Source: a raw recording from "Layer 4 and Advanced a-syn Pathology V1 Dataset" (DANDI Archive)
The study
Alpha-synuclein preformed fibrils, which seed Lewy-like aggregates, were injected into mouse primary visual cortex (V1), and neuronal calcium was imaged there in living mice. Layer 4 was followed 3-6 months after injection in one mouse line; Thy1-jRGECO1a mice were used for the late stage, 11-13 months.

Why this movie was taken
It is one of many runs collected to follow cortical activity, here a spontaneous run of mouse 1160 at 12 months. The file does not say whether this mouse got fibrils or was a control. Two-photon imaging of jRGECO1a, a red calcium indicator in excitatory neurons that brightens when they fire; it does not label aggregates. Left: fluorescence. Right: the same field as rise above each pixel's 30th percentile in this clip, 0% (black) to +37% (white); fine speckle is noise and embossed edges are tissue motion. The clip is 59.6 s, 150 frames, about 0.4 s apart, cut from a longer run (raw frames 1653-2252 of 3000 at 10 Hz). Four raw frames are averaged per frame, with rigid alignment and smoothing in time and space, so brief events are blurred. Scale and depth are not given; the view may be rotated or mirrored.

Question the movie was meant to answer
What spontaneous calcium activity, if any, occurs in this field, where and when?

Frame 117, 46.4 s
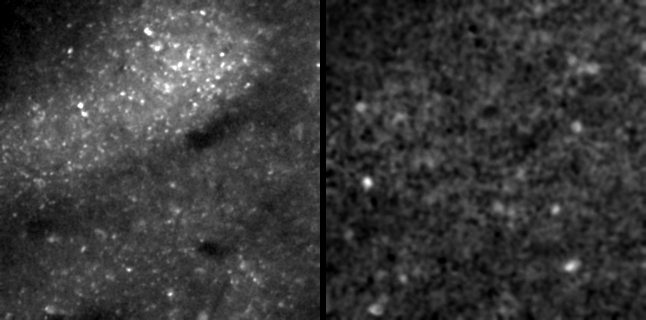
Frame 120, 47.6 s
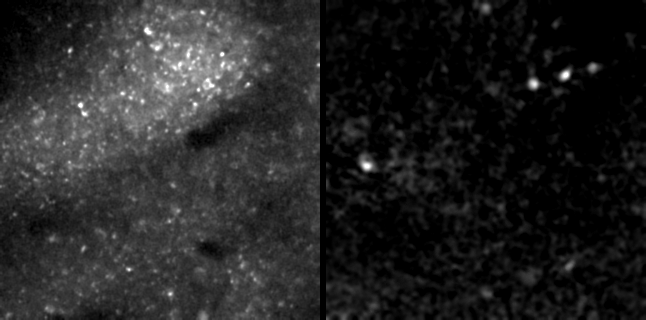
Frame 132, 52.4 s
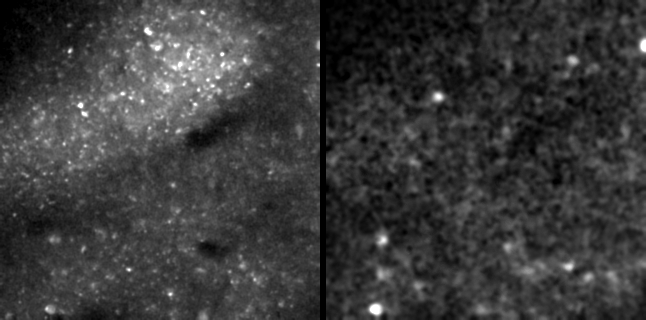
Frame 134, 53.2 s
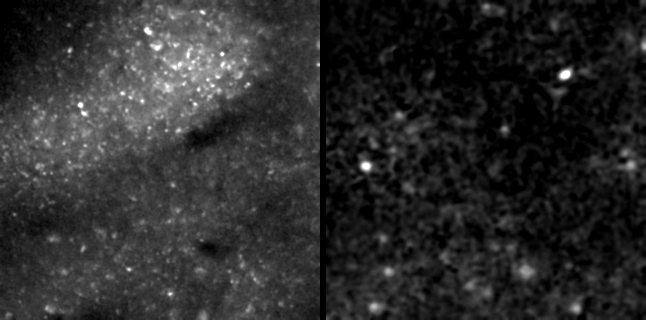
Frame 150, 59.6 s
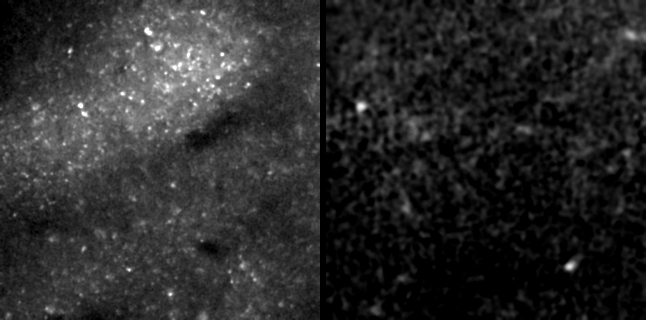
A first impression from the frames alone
Distant pair fires together in three late episodes, mostly as the neuropil signal falls. Seen: both sites are strong at 47.6 s, at 53.2 s and around 55.2-56.0 s, with largely dark tissue between them, while closer neighbours follow other time courses. The notes report a correlation of 0.8, above every time-shifted control. The pairing is not obligatory: at 54.4 s the far-end site stays bright while its partner is lost. Inference: they could belong to an ensemble with shared long-range input that arrives late in each event. Two branches of one neuron are less likely, given the separation and the dissociation at 54.4 s. Only three episodes support this, all in the last 13 s.

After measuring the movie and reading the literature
Two far-apart brain spots flash together three times
Two small spots on opposite sides of a patch of living mouse visual cortex lit up together three times in the last 13 seconds of a one-minute recording, but four of five other recordings also hold strongly matched distant pairs, so it looks like ordinary group firing of scattered nerve cells.

Two limits come first. The rest of the run is unavailable and the pair falls in none of five other movies, so persistence is untested. And once shifts are confined to the late window, the pair is not significant as the best of many: p 0.06-0.26 over eight settings.

What is seen: two compact calcium sites 219 pixels apart light together in 3 of 3 large events of the second site, near 48, 53 and 55.6 s. With local surround subtracted the correlation is 0.79, at zero lag. Dropping any one event leaves 0.68-0.80. Half-rise times agree within about 0.2 s, with no consistent leader. At 54.4 s one site is at 47% and the other at 6%, and the first fires alone three more times.

Could processing make this? Frame averaging and smoothing blur timing, so synchrony finer than about 0.4 s is unproven. The shifted controls carry the same smoothing, so it does not by itself explain the correlation. The excerpt matters more: all three events fall in its last 13 s. Static spots change -4% at the events and shifts stay under half a pixel. Removing the population mean changes nothing, but adding image similarity, a crude focus index, lowers the correlation to 0.66, below another pair's 0.71. The transients themselves affect that index, so focus is unlikely but not excluded. The claimed link to falling neuropil fails: only 1 of 3 events clearly coincides with a fall, and correlation with its slope is -0.18.

How special is the pair? It ranks first of 2183 pairs and passes whole-clip (p 0.005) and block-shift tests. But seven late pairs reach 0.8, and four of five other movies, from three mice, also contain more distant pairs above 0.6 than their shifted controls. The fifth has only four sites. Single best pairs in those movies do not always pass (30-frame block p 0.065 and 0.075 in two). After regressors the counts fall to 5-23, with controls not recomputed.

The likeliest reading is two members of a sparse co-active group, since other sites follow the same events more weakly. Chance in a busy period is a serious rival; two branches of one neuron fit poorly because the sites dissociate. Shared input, long-range origin and any fibril effect are untested, and treatment is unknown.

The nearest opened paper already describes spontaneous ensembles in mouse visual cortex; weak dependence of correlation on distance is also published. No source paper was found. This is a correct observation of an ordinary phenomenon.

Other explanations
1. Chance alignment in a busier late period, picked as the best of many pairs: about 22%. For: late-only familywise p 0.06-0.26 over eight settings; 7 of 373 late pairs at r >= 0.8. Against: whole-clip p 0.005 and block-shift p <0.002 to 0.017; half-rise times within about 0.2 s in 3 of 3 events.
2. Two processes of one neuron: about 8%. For: tuft branches of one layer 5 cell reach r = 0.92, and the neuropil is full of small spots. Against: B drops out at 54.4 s and A fires alone three times, whereas branch-specific events are under 3% there, mostly the smallest. A's solo events are also its smaller ones, and field size is unknown, so this is not excluded.
3. Motion, focus or brightness: about 5%. For: image similarity r about -0.4 with both sites, pair r down to 0.66 after regression. Against: 93 static spots change -4%, shift at most 0.4 px, global r near zero. Axial tilt was not measured directly.

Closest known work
Nearest: PMC8376248 (opened, passages read): co-active ensembles in mouse visual cortex during spontaneous activity, tested with circular shifts. Same: co-active sets above shifted controls. Differs: layer 2/3, GCaMP6, no fibril injection described in the passages read, many cells over weeks. Left as new: only the indicator, age and possible fibril treatment of this example; no new phenomenon.
PMC4338011 (opened, passages read): spontaneous pairwise correlations in mouse V1 fall only weakly with distance (r -0.06 to -0.07). Differs: averages over 26350 pairs, chemical dye.
PMC8643497 (opened, passages read): 9 months after striatal fibril seeding, pairwise correlation rose during whisking but not in stationary epochs. Differs: S1, striatal injection, known controls.
PMC6974354 (opened, passages read): tuft branches of one V1 layer 5 neuron, r = 0.92; used to weigh the one-cell rival.

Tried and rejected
Global/neuropil contamination: r unchanged after population-mean removal. Repeated frames and lateral motion: rejected. Focus: not fully rejected, r falls to 0.66 with similarity regressors. One site leading: half-rise order inconsistent, differences about 0.2 s or less, below the blurred 0.4 s sampling. Locking to falling neuropil: not supported. Dependence on one event: rejected, leave-one-out r 0.68-0.80. Following the pair into the other same-mouse runs: failed. Best-pair significance in other movies under whole-clip shifts: p 0.014, 0.055, 0.005, 0.003, 0.225; under 30-frame blocks 0.065, 0.075, <0.002, <0.002, 0.33. So single best pairs are not significant everywhere, while the excess of pairs above 0.6 is (4 of 5).

